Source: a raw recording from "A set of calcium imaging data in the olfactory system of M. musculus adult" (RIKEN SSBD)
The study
In vivo two-photon GCaMP imaging at several stages of the adult mouse olfactory system (sensory neurons, their axon terminals in glomeruli, mitral/tufted cells), comparing activity during nasal airflow and during odors at several dilutions.

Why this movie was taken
It is one of many odor recordings and was not chosen for what it shows, so it may be uneventful. The mouse is living and tracheotomized, with artificial sniffing (one cycle per 0.6 s, inferred). GCaMP3 reports calcium in mitral/tufted cells of the olfactory bulb (dendrites in glomeruli, inferred). The odor is beta-citronellol, 1:100 (from the file name). Stimulus times are not recorded; onset near 55 s is inferred from other trials of the series, and offset is unknown. Both panels show the same 509 x 509 µm field (1.99 µm per pixel). Left: fluorescence in gray, fixed contrast, lightly smoothed. Right: dF/F against the mean of 48-53 s; black no change, red +30%, yellow +80%, white +150% or more, blue -25%, cyan -50%. 88 frames, 0.429 s apart, cover 39.9-77.3 s of an 81 s recording. A 3-frame running mean blurs timing; there is no motion or bleaching correction and detector offset is not subtracted. Single sniffs are not resolved; fast flicker or banding may be aliasing.

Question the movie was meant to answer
Does calcium signal in this field change over the recording, and if so where, when and in which direction?

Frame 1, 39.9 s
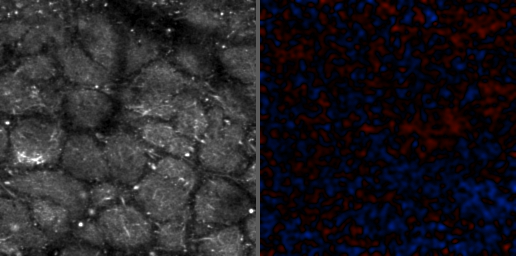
The dorsal olfactory bulb is at rest here, with its glomeruli carrying only weak ongoing activity. Each rounded, closely packed territory in the GCaMP3 image is probably one glomerulus, filled with the apical dendritic tufts of its mitral and tufted cells; the brighter strands inside several of them look like thicker dendrites, and the dark seams would be periglomerular cell bodies and vessels, which lack the sensor.

In mice, sensory neurons expressing the same odorant receptor converge on one or two glomeruli per half bulb. They release glutamate onto the tufts, calcium enters through glutamate receptors and voltage-gated channels, and local interneurons restrain or suppress neighbours. Airflow alone can drive some of these neurons, so artificial sniffing may keep the tufts rhythmically active without odor. Beta-citronellol will test which glomeruli are excited, which are inhibited, and for how long.

About 15 s before the inferred onset, calcium departs little from the 48–53 s reference. A few neighbouring glomeruli right of the centre are slightly above it, and a group nearer the lower right corner slightly below. These differences span whole territories, so they may be airflow-driven or spontaneous fluctuations, though sniff aliasing or slight focus drift could also produce them. None resembles an odor response.

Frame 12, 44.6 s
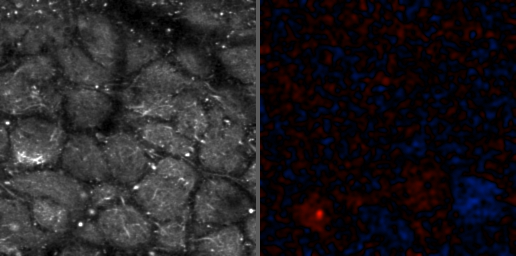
The bulb is still in its pre-odor state, but single glomeruli now show activity of their own. In the lower left, one glomerulus rises modestly above reference by 42.5 s and stays raised to the current frame. From 43.8 s a spot roughly 15 µm across stands out on its right side, at about +30% or more, while the surrounding tuft signal weakens. In other work, external tufted cells burst spontaneously and can recruit their glomerulus's other tufts, so the spot may be one such cell body or a thick dendrite. Its rise after the wider signal does not show that it started the event.

The glomerulus near the lower right corner behaves differently: below reference at 39.9 s, slightly above at 40.8 s, near reference, then clearly below again. This reversal fits a fluctuation, probably airflow-driven and possibly aliased sniffing, better than lasting inhibition. Its neighbours do not follow it together, which argues against a field-wide focus shift.

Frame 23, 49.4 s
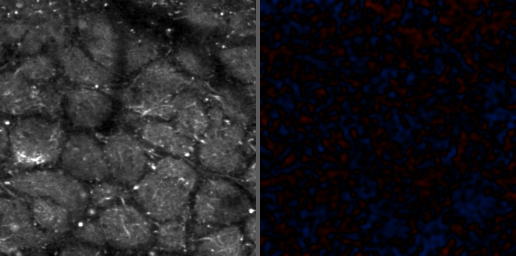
The glomeruli keep fluctuating one at a time without odor, and the local event in the lower left has ended. Its small spot fades through 46.8 s and is lost by 47.6 s, after the surrounding tuft signal. A course of about 3 s outlasts a single GCaMP3 transient, so one cell or dendrite probably fired repeatedly before falling silent.

Elsewhere, a small glomerulus near the bottom edge, right of centre, rises briefly at 45.5 s, and the larger one to its left, with the thick dendrite, rises at 48.5 s and is back to reference or slightly below by 49.4 s. The lower-right glomerulus climbs from its dip to slightly above reference at 46.8 s, then sags weakly again, strengthening the case for fluctuation over lasting inhibition. Separate timing suggests each glomerulus has its own drive, spontaneous bursting or airflow input, though sniff aliasing remains possible.

The present quiet is partly built in, since this frame lies inside the reference window.

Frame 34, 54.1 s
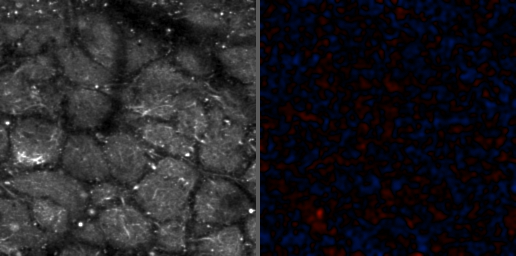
The bulb still shows no odor response, but the glomerulus in the lower left is active again. By 53.2 s its tufts rise about 5% above reference. By 54.1 s the broader signal has weakened, leaving a compact spot on its right side at about +15–20%, in the same place as around 43 s but fainter than the +30% reached then. This repeat, roughly 11 s later, makes random noise less likely and suggests that the same cell body or thick dendrite fires in recurrent bouts, perhaps an external tufted cell, a type that bursts spontaneously in slices (PMC5776129). The bout starts before the inferred onset, so it is probably spontaneous or airflow-driven, though the odor time is uncertain.

Other glomeruli keep their own timing. The lower-right one swings slightly above reference at 51.9 s and about 5% below by 53.6 s, again against lasting inhibition. The glomerulus with the thick dendrite dips weakly at 51.1–51.9 s and recovers, while one right of the centre rises briefly at 52.4 s. Sniff aliasing may contribute to these weak swings.

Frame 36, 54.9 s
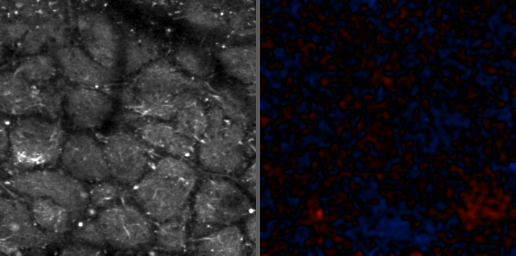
The lower-right glomerulus is raising calcium across almost its whole tuft territory, but only by about 5%, the size of its swings at 40.8 and 46.8 s, so this is probably another resting fluctuation rather than the start of odor input. The rise is faint at 54.5 s and fills the territory by 54.9 s. Signal spread through the neuropil suggests that many tufts share one drive, as expected from common receptor-neuron input, unlike the lower-left spot, which stays near +20% and confined to its cell or dendrite.

Over the same interval, the glomerulus with the thick dendrite falls about 4% below reference, and a patch right of the centre dips weakly. Interneurons recruited by an active glomerulus can inhibit others, which could explain opposite changes. However, a similar pairing appeared around 51.9 s, before the inferred onset, so opposed airflow rhythms or sniff aliasing remain at least as likely. In two repeat trials the lower-right glomerulus is below reference at this same time, which also favors fluctuation over an early odor response.

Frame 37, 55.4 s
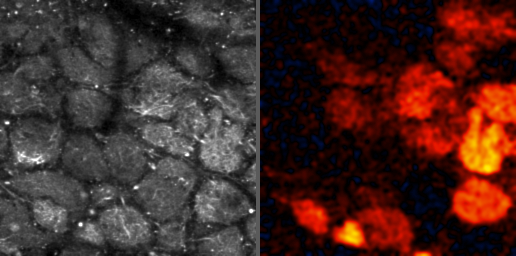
The odor response has probably begun: many glomeruli switch from rest to strong excitation together within about one frame, unlike their earlier separate swings. Calcium rises most, roughly +55–75%, in the glomerulus above the lower-right one and in a small glomerulus near the bottom edge, while the lower-right one (about +37%) and several toward the upper right rise less. Sharp territory borders suggest that beta-citronellol activates several receptor types, whose sensory neurons release glutamate onto their own tufts. A dilution of 1:100 may recruit low-affinity receptors too.

Selectivity remains: most left-side glomeruli, and the large one left of the lower-right glomerulus, stay near reference, which argues against focus drift. In the lower left, activity spreads from the spot to the whole glomerulus, as expected when shared input replaces one cell's bursting.

The thick-dendrite glomerulus reverses from its dip to a rise, weakening the lateral-inhibition idea. The lower-right one does not lead: it rises no faster than the strongest glomeruli. Glomeruli higher in the field lag slightly, which may only mean that the scan reached them before the odor took effect in this frame, because the lag differs between repeat trials.

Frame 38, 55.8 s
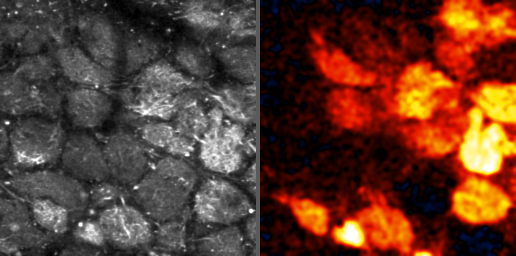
The odor response doubles from the previous frame, in glomeruli that were already active, which supports the view that 55.4 s was its onset. The glomerulus above the lower-right one goes from about +60% to +120%, the small one near the bottom edge from +55% to +116%, and the lower-left one from +25% to +47%. Such an even doubling is what averaging over three frames makes of a sudden step, so these tufts probably gained most of their calcium within one 0.43 s frame, about one sniff, and the apparent build-up says little about slow recruitment. The large central glomerulus reaches about +60%. The unequal strengths fit each glomerulus's receptor setting its sensitivity to beta-citronellol, although scan timing may still hold back the upper ones.

Weaker responders also become clear: an elongated glomerulus and a round one below it, left of the central one, climb to roughly +30%. A quiet seam still separates them, so excitation is not simply spreading through the tissue. Within the central glomerulus calcium is patchy, perhaps because its tufts differ in drive or sensor content.

Several neighbours stay near reference. Those at the lower right are at most slightly below, too weak to establish inhibition.

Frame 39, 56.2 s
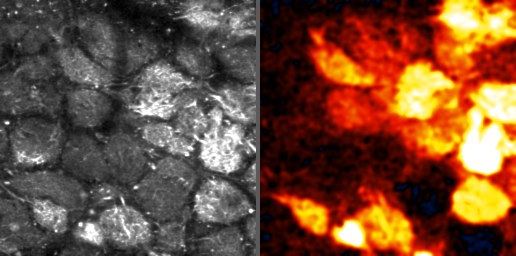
Odor excitation nears its peak, but glomeruli now differ in pace. The glomerulus above the lower-right one and the small one near the bottom edge complete their step at about +170% in the fluorescence itself, beyond the dF/F scale. The large central glomerulus passes +80% across nearly all its tufts, averaging about +105%, and the upper-right group and the one at the right edge climb as steeply. On the left, the elongated glomerulus nearly doubles to about +53%, whereas the round one below it barely gains, at about +33%. Averaged values of +14, +27 and +33% fit a jump to about +40% that is already fading in the latest frame averaged here, so its tufts are probably not weakly driven but briefly driven, perhaps because input adapts or inhibition follows quickly.

The territory above the elongated and central glomeruli rises too, to about +25%. It may be a late, weak responder, though fluorescence from bright tufts out of focus could contribute in such dim tissue.

The large glomerulus left of the lower-right one still does not join, and the bottom-right corner is at most about 2% below reference. That is no larger than the dips before odor, so it gives no evidence for lateral inhibition.

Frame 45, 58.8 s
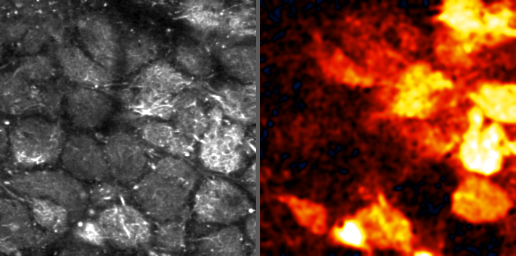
The odor response passes its peak at about 56.7 s and relaxes at a different rate in each glomerulus. The round glomerulus left of the central one drops out first, falling from about +33% at 56.2 s to +13% by 57.1 s and +8% by 57.9 s. That is close to as fast as the averaged GCaMP3 signal can report, so its tufts probably stopped firing abruptly, through fast adaptation, feedback or lateral inhibition; repeat trials show the same brief response. The central, elongated and lower-right glomeruli decline gradually, still well above reference. Receptor-neuron adaptation and presynaptic inhibition of their terminals could explain this, as could falling odor. The small glomerulus near the bottom edge declines too, from about +170% to +155% in the fluorescence itself, still off the dF/F scale.

The territory above the elongated glomerulus falls from about +32% to +22%, less steeply than the elongated one (+61% to +32%). It fades with the surrounding dim tissue, so a weak response of its own and out-of-focus light remain hard to separate.

At the left, the glomerulus with bright strands joins late and weakly, holding about +7% from 56.7 s. The large glomerulus left of the lower-right one stays about 4% above reference, so it shows no inhibition.

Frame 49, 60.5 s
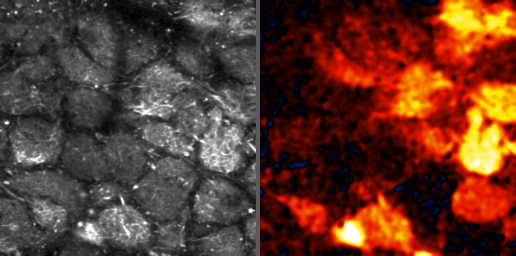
The odor response keeps sagging slowly in every on-scale responder, with no glomerulus switching off. The lower-right glomerulus falls most clearly, from about +55% at 58.8 s to just above +30%, the central one slips from about +73% to +53%, and the glomerulus above the lower-right one comes back within the scale at about +105%. A decline over seconds is slower than GCaMP3's own decay, so mitral and tufted cells are probably still being driven on each sniff, but by weakening input. Receptor-neuron adaptation, presynaptic inhibition or thinning odor could all do this. In another mouse study, habituation of glomerular responses over tens of seconds lay mainly in the sensory neurons rather than at their terminals (PMC4585128). An abrupt odor offset is less likely, though slow clearance would look similar.

The small glomerulus near the bottom edge remains mostly off scale but sags with the others, from about +155% to +135% in the fluorescence itself. The territory above the elongated one fades from about +22% to +16%.

The large glomerulus left of the lower-right one stays about 2–4% above reference, so it neither joins the response nor shows inhibition.

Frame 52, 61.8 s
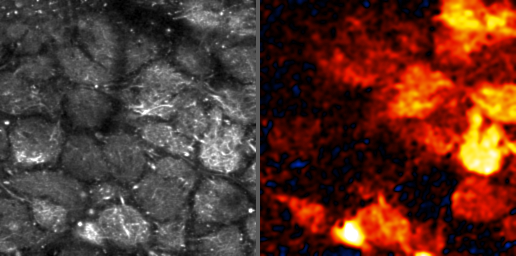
The odor response keeps waning, but unevenly: weaker and intermediate responders lose more of their calcium than the strongest. Between 60.5 and 61.8 s the elongated glomerulus slips from about +25% to +20%, the lower-right one from +32% to +25%, and the central, thick-dendrite and upper-right ones lose about a seventh. The glomerulus above the lower-right one stays near +100%, and the small one near the bottom edge loses under a tenth, at about +123% on average. GCaMP3 would fall noticeably within this interval if firing stopped, so the strong glomeruli are probably still driven on each sniff, over 6 s after onset.

If odor is thinning, receptors most sensitive to beta-citronellol might stay near saturation while others lose input; stronger adaptation or inhibition in the weaker glomeruli would look similar, and sensor saturation could flatten the strongest signals.

A small glomerulus beside the thick-dendrite one moves the other way, from about +9% to +17%. It fluctuates at rest, so it is probably adding its own swing to a weak odor response. The large glomerulus left of the lower-right one stays near reference, with no dip beyond noise.

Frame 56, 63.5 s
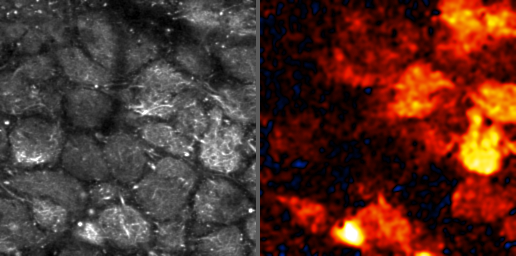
The odor response is still running down gradually, and the stronger glomeruli now share in the decline. The upper-right group falls from about +60% to +50%, the glomerulus above the lower-right one from about +100% to just above +80%, and the lower-right one from +25% to +20%. The small one near the bottom edge slips from about +123% to +115%. This weakens the idea that strong glomeruli are held at saturation. The central glomerulus barely changes, near +45%. With no glomerulus collapsing at GCaMP3's decay speed, sniff-driven input probably persists, weakened by adaptation, presynaptic inhibition or thinning odor.

The large glomerulus left of the lower-right one is back at its pre-odor level by 62.3–62.7 s and about 2% above it by 63.5 s. Only scattered points fall below reference, so its tufts show neither excitation nor measurable inhibition. The small glomerulus beside the thick-dendrite one gives back its brief rise, falling from about +17% to +9%, as expected of one of its own fluctuations riding on the odor response.

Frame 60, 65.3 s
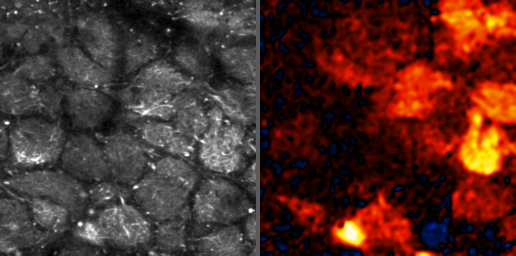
One small glomerulus falls below its pre-odor calcium level while its neighbours stay excited. It lies below the large glomerulus left of the lower-right one, beside the thick-dendrite glomerulus. It had been about 9% above reference at 63.5 s, crosses reference by 64.8 s, and by 65.3 s nearly its whole territory is down, by about 6% on average. Its neighbours do not follow, which argues against bleaching or focus drift. Its tufts must have carried tonic or airflow-driven calcium to lose. It dipped by the same amount around 41 s, before odor, so the likeliest cause is its own slow swing, now returning after a rise near 62 s; brief inhibition by periglomerular or short-axon cells cannot be excluded. The dip comes about 10 s after odor onset, while excitation wanes, so simple inhibition scaled to neighbouring activity explains it poorly.

Meanwhile the central glomerulus drops from about +44% to +34%, the one above the lower-right one from about +82% to +72%, and the right-edge one sags. The small bright one near the bottom edge falls from about +115% to +99%, so its drive is probably weakening too. The lower-right glomerulus holds near +18–20%.

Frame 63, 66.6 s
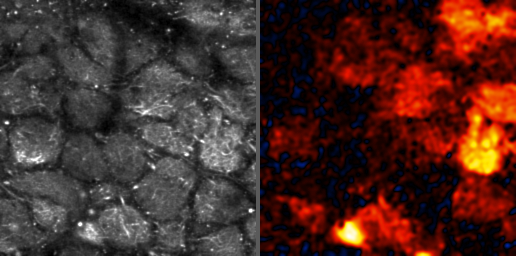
The small glomerulus beside the thick-dendrite one regains its calcium, so its tufts were probably silenced only briefly. Its dip is still clear at 65.7 s, is gone by 66.1 s, and by 66.6 s it stands about 7% above reference, so it was down for roughly 1–2 s. This recovery while neighbouring odor responses continue argues against sustained odor inhibition. A pause in tonic or airflow-driven firing, brief local inhibition or aliased sniffing would fit better.

The odor response keeps running down. The central glomerulus slips from about +34% to +25% across its whole territory, and the elongated one and the territory above it fade slightly. The glomerulus above the lower-right one sags only a little, to about +68%, and the small bright one near the bottom edge stays above +90%. These slow, shared declines still suggest weakening sniff-driven input rather than an abrupt odor offset.

At the left, the glomerulus with bright strands stays about 7–8% above reference, as it has since about 1 s after odor onset. While its stronger neighbours fade, it hardly declines, so it probably belongs to the odor response as a weak, non-adapting member.

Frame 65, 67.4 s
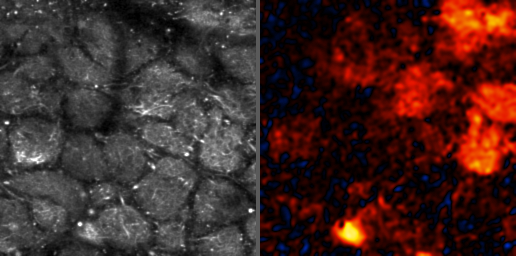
The slow rundown gives way to an abrupt fall in a subset of glomeruli, the first sign that odor drive may be ending, about 12 s after onset. Little changes by 67.0 s. By 67.4 s, the lower-right glomerulus drops from about +15% to +4%, and the thick-dendrite and lower-left ones lose most of their rise. The glomerulus above the lower-right one falls from about +68% to +41%, and the small bright one near the bottom edge from about +94% to +70%. Such a step approaches GCaMP3's own decay speed, so mitral and tufted firing there has probably stopped or fallen sharply.

The central and upper-right glomeruli barely change. They may keep receiving input from receptors that release odor slowly, or the others may be inhibited. But the losses are concentrated lower in the field, so if the raster scans downward, one shared odor offset could reach those glomeruli first. A prompt fall in the rest would support this; recovery would favor a sniff-related swing.

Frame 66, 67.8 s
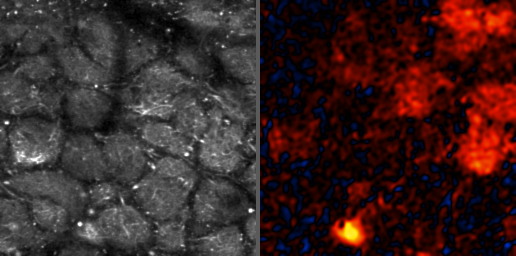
The odor response now collapses in the glomeruli that held out a frame ago, so a shared loss of odor drive is the likeliest cause. The upper-right group drops from about +41% to +26%, the right-edge glomerulus from +35% to +23%, and the central one from +23% to +17%. Meanwhile the lower-right and thick-dendrite glomeruli stay near reference instead of rebounding, which argues against a sniff-related swing. A lag of about one frame between the lower and upper glomeruli fits raster timing, and weakens my suggestion that the central and upper-right ones kept their input through slower odor release; in one repeat trial the upper-right and right-edge glomeruli fall without this lag.

Remaining calcium is probably mostly GCaMP3 decay, plus any firing driven by odor still clearing from the mucus. The small glomerulus near the bottom edge still averages about +60%, having lost a smaller share of its calcium than the upper-right group, so its receptors may be sensitive enough to keep responding to that residue, although sensor saturation could also slow its fall. At the left, the glomerulus with bright strands keeps a weak +6%.

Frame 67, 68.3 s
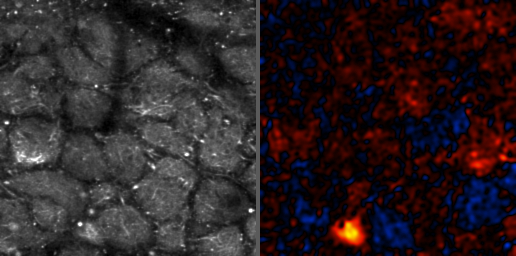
The odor response has now ended in most glomeruli, and several that lost it first fall below their pre-odor calcium. In one frame the upper-right group drops from about +26% to +8%, the right-edge one nearly to reference, and the glomerulus above the lower-right one from +30% to about +13%. This is about as fast as the averaged GCaMP3 signal can report, so little drive probably remains there. The small glomerulus near the bottom edge still averages about +48%, with a core near +75%, too slow for decay alone unless its sensor is saturated, which favors continued input from sensitive receptors.

The lower-right and thick-dendrite glomeruli sink to about 5% below reference across their territories, with a similar weaker dip at the lower left; two glomeruli between the central one and the one above the lower-right also dip by 3–4%. Neighbours that never responded stay near reference, arguing against bleaching. Lingering inhibition or post-odor silence in sensory neurons could remove tonic, airflow-driven firing, although swings of this size preceded odor; only persistence would establish a true undershoot.

Against the general fall, a process on the right border of the glomerulus above the lower-right one starts to brighten.

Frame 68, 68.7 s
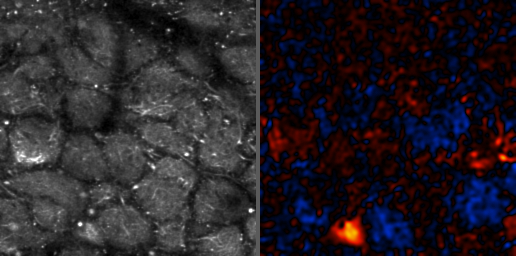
The odor response has left most tufts, but a few individual processes gain calcium as it goes. In the glomerulus above the lower-right one, the diffuse tuft signal falls to about +7%, exposing compact spots and a thin strand along its right border. One short process there climbs from about +18% at 67.4 s to +40%, with a peak above +60%, while its surroundings collapse. Tissue shift or slow calcium clearance would not make it rise, and the same process brightens after the response collapses in two repeat trials. It is probably a neuron excited by odor offset. In other work, some juxtaglomerular neurons, most of them hugging a glomerulus's border, fire when an odor ends (PMC3578271); here an external tufted cell released from inhibition is a guess.

The lower-right and thick-dendrite glomeruli sit about 8% below reference, and the two beside the central glomerulus about 7%, more uniformly than a frame ago. A shared undershoot after odor loss fits a pause in tonic, airflow-driven firing, through lingering inhibition or quieter sensory neurons. Averaging makes consecutive frames overlap, so its persistence is still weakly tested.

The small glomerulus near the bottom edge still averages about +40%, again favoring continued input over GCaMP3 decay alone.

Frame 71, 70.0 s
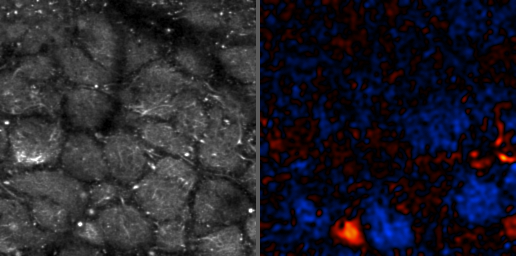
Calcium in several former responders stays below its pre-odor level, so the undershoot now looks more like a real after-effect of odor than a momentary swing. The lower-right and thick-dendrite glomeruli deepen to about 11–12% below reference and fill in across their tufts, twice the size of most of their pre-odor dips, and the pair beside the central glomerulus stays about 7% down. The dip now spans more than two sniffs and samples that no longer overlap through averaging, and the same glomeruli dip after odor in two repeat trials. Adapted receptor neurons or lingering inhibition could withhold tonic, airflow-driven firing; in other work, suppressed mitral and tufted calcium nearly always came with reduced glutamate input (PMC8059884). The right-edge and upper-right responders fall 3–4% below reference while non-responders do not, so bleaching is not the main cause.

The process on the right border of the glomerulus above the lower-right one peaks at about +45% near 69.1–69.5 s while tufts around it darken. A rise lasting over a second after odor loss supports firing triggered by offset rather than slow clearance.

The small glomerulus near the bottom edge slips from about +40% to +30%, still slower than GCaMP3 decay, so some sensory input probably lingers.

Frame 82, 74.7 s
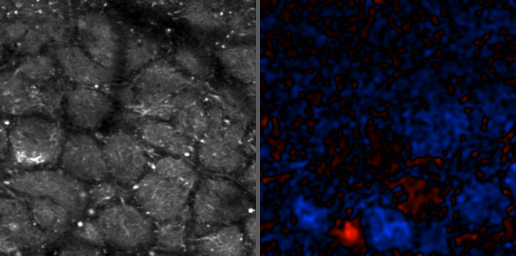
Several former responders stay below their pre-odor calcium for more than 6 s, making a slow post-odor after-effect far likelier than the brief swings seen before odor. The thick-dendrite and lower-left glomeruli hold about 10–12% down through 74.7 s, the lower-right one only eases from about 12% to 8% below, and the pair beside the central glomerulus stays about 7% down. Among the responders, those that fluctuated most before odor now sit lowest, while steadier ones such as the elongated and central glomeruli return within a few percent of reference. That pattern suggests the loss of ongoing, airflow-driven or spontaneous firing, withheld by adapted receptor neurons or lingering inhibition. No new bout appears at the lower-left spot.

The large glomerulus left of the lower-right one, which never joined the response, holds about 2% above reference from 71.7 s, mostly in its lower part. Bleaching alone cannot explain these opposite changes.

The process on the border of the glomerulus above the lower-right one falls back to reference by 71.3–71.7 s, after about 3 s of activity, and brightens again weakly near 73 s, as a neuron firing in bursts would. The small glomerulus near the bottom edge sinks gradually from about +30% to +17%, too slowly for GCaMP3 decay alone, so residual odor or prolonged firing probably still drives it.

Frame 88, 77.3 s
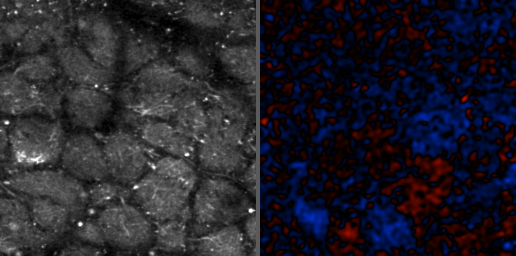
The bulb ends the movie without odor excitation in most glomeruli, and some drift separately again. The lower-right glomerulus stays about 10% down to 76.0 s, then climbs to about 3% below reference by 77.3 s. It may be regaining its airflow-driven or spontaneous input, though a rise over the last few frames could also be one of its swings.

The large glomerulus to its left recruits more of its tufts, including its upper part by 76.4 s, but reaches only about +5%. It keeps rising as its neighbour recovers, so simple mutual inhibition explains it poorly.

The lower-left glomerulus and the pair beside the central one stay 7–10% down, and the thick-dendrite one about 8%, about 9 s after odor loss, which still supports a slow after-effect. Glomeruli that never responded end at or slightly above reference, so bleaching cannot be the main cause of the dips. The small glomerulus near the bottom edge sinks to about +8%, with a core near +15%, so its residual drive is nearly spent.

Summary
In the olfactory bulb, sensory neurons sharing an odorant receptor excite the mitral and tufted dendrites of particular glomeruli, while local interneurons restrain them. GCaMP3 reports the resulting dendritic calcium. From 39.9 to about 54.9 s, glomeruli fluctuated weakly and separately, mostly within about 7%, and a spot at the lower left was active near 44 and 54 s.

Around 55 s many glomeruli rose together, the strongest to about +170%, while others stayed near reference. In the strongest the rise was nearly a step, largely complete within one frame. This fits beta-citronellol driving several receptor types. The response peaked around 56.7 s, then sagged over about 10 s, consistent with adaptation, presynaptic inhibition or thinning odor. One round glomerulus had lost most of its response by 57.1 s.

Between 67.0 and 68.3 s the remaining responses collapsed, probably as odor drive ended. Several former responders then fell about 7–12% below their pre-odor calcium, a process bordering one glomerulus brightened for about 3 s, and a small glomerulus near the bottom edge declined slowly to about +8% at 77.3 s.

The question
The movie clearly shows that calcium changes, and where, when and in which direction. The main change is an increase in a subset of glomeruli: the central, upper-right, right-edge, lower-right and several bottom ones. It is absent at 39.9 s, present at 55.4 s, sustained at 61.8 s and collapsing by 67.8 s. A weaker decrease follows from 68.3 s and is still visible at 77.3 s in some glomeruli. It exceeds most pre-odor swings, lasts far longer, and recurs in the same glomeruli in two repeat trials.

Cause is answered only partly. Stimulus times are unrecorded, so linking the rise to odor rests on its synchrony and on the matching time in repeat trials. Lags between upper and lower glomeruli may be scan timing, and sniff-by-sniff timing is unresolved. No glomerulus is convincingly inhibited during the odor.

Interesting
1. A process on the border of the glomerulus above the lower-right one brightens as its tufts lose the odor response, reaching about +45% near 69 s and ending by about 71.5 s. It does so in all three trials, so I am confident of an offset response; the cell type is a guess. Varying odor duration and labelling cell types would test it.

2. The thick-dendrite and lower-left glomeruli and the pair beside the central one stay below reference for about 9 s after odor loss. Among responders, those that fluctuated most at rest undershoot most, which suggests lost ongoing firing. Whether sensory neurons fall quiet or inhibition lingers is open. Terminal imaging, blank trials and stopping airflow would test it.

3. The round glomerulus left of the central one loses its response within about 2 s while neighbours continue, also in repeats. Inhibition or rapid adaptation could produce it. Terminal imaging and GABA receptor block would separate them.

4. The small glomerulus near the bottom edge fades over roughly 9 s after its neighbours collapse, in every trial. Its receptor may detect residual odor, or its tufts may keep firing. A dilution series with measured odor offset would test it.

